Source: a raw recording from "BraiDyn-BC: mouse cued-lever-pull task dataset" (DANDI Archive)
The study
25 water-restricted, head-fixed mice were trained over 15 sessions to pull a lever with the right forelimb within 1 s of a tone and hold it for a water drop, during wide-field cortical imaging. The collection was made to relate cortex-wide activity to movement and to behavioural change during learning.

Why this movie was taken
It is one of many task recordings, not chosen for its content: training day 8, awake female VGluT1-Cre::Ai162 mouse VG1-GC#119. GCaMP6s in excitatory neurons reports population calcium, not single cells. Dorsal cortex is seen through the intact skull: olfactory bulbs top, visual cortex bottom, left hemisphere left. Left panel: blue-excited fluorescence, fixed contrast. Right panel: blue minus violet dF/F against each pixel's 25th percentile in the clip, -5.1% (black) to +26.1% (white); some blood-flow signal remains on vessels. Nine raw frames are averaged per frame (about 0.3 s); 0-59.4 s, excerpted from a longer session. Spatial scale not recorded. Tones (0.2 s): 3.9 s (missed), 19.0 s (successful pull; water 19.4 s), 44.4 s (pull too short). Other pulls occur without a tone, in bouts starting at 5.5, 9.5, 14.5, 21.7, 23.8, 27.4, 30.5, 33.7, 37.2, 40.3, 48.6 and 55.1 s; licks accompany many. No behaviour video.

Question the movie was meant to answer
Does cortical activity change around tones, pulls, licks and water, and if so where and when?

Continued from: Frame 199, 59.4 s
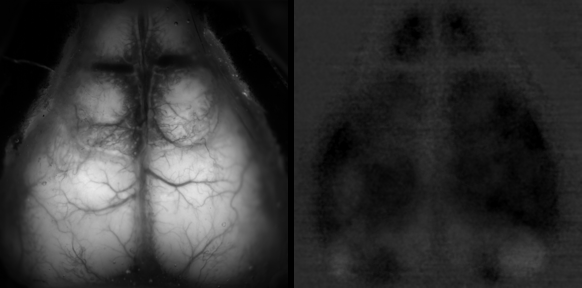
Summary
Excitatory populations across dorsal cortex of this thirsty mouse alternate between near-silence and broad, bilateral activation, and the activations mostly accompany pulling or licking. In a typical episode, frontal, lateral (probably face) and limb sensorimotor cortex become active within about a second (5.7-6.6, 9.6-10.2, 15.3, 34.2-35.1, 56.1 s). Frontal activity then fades, usually 0.3-0.9 s before limb cortex, ahead of near-global quiet (7.8, 16.8, 39.0, 42.6, 48.0 s). In the long bout from 48.6 s, frontal cortex faded while pulling continued. Frontal activity sometimes precedes limb cortex (13.8, 18.6, 30.0, 36.6, 44.7 s). Limb cortex is also high while the mouse licks without pulling (0.0-1.5, 20.4-21.6, 25.2-27.3 s). Visual and posterolateral cortex bursts without a pull or lick (13.5, 43.8, 52.5 s), twice with the body still throughout. The olfactory bulbs trail limb cortex by about 0.6 s. Falls faster than GCaMP6s decay probably combine reduced firing with delayed blood inflow.

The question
Partly. Cortical activity clearly changes around pulls: frontal, lateral and limb areas rise on both sides near bout onset, and limb cortex usually outlasts frontal cortex. Tones are unresolved. Posterior cortex rose after the missed tone (4.5-4.8 s) and in the frame spanning the successful one (18.9-19.2 s), but also without a tone (13.5, 43.8 s). Anterolateral frontal cortex jumped to about 25% at 44.7 s, after a tone and 0.3-0.6 s before the first pull, but it also rose at 18.6 s before a tone; in this mouse's session a day earlier it rose before uncued pulls too, so it fits action preparation better than hearing. Water had one trial: limb activity was strong at 20.7 s, after pulling stopped but during licking, and similar levels occurred in unrewarded licking or pulling. Licks and pulls overlap at onset but separate later: each alone goes with high limb calcium (about 14-18%). Three tones, 0.3 s averaging, no video and residual blood flow limit timing and cause.

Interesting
1. Medial frontal cortex led limb cortex before three uncued bouts (13.5-13.8, 29.7-30.3, 36.6 s), twice with visual cortex and at 36.6 s with retrosplenial cortex, but showed no clear lead before 5.5, 33.7 or 55.1 s. It could signal self-initiated preparation, arousal or whisking. Confidence: moderate for the pattern, low for its meaning. Test: align many uncued pulls with face video and pupil, then silence this area.

2. Right limb cortex, ipsilateral to the pulling limb, peaked higher than the left in about 10 of 15 active periods (6.6, 20.7, 41.4 s). Postural bracing or use of both forelimbs could explain it; unequal labelling or optics could bias it. Confidence: moderate. Test: track all limbs, map sensory responses and switch the pulling limb.

3. The bulbs were often low at cortical onset and rebounded late (30.6-31.5, 36.6-38.1, 40.2-41.7, 54.9-57.3 s). Sniffing may pause and resume with the pull cycle. Confidence: moderate for recurrence, low for cause. Test: record respiration, control odours and check movement artefacts in GFP mice.

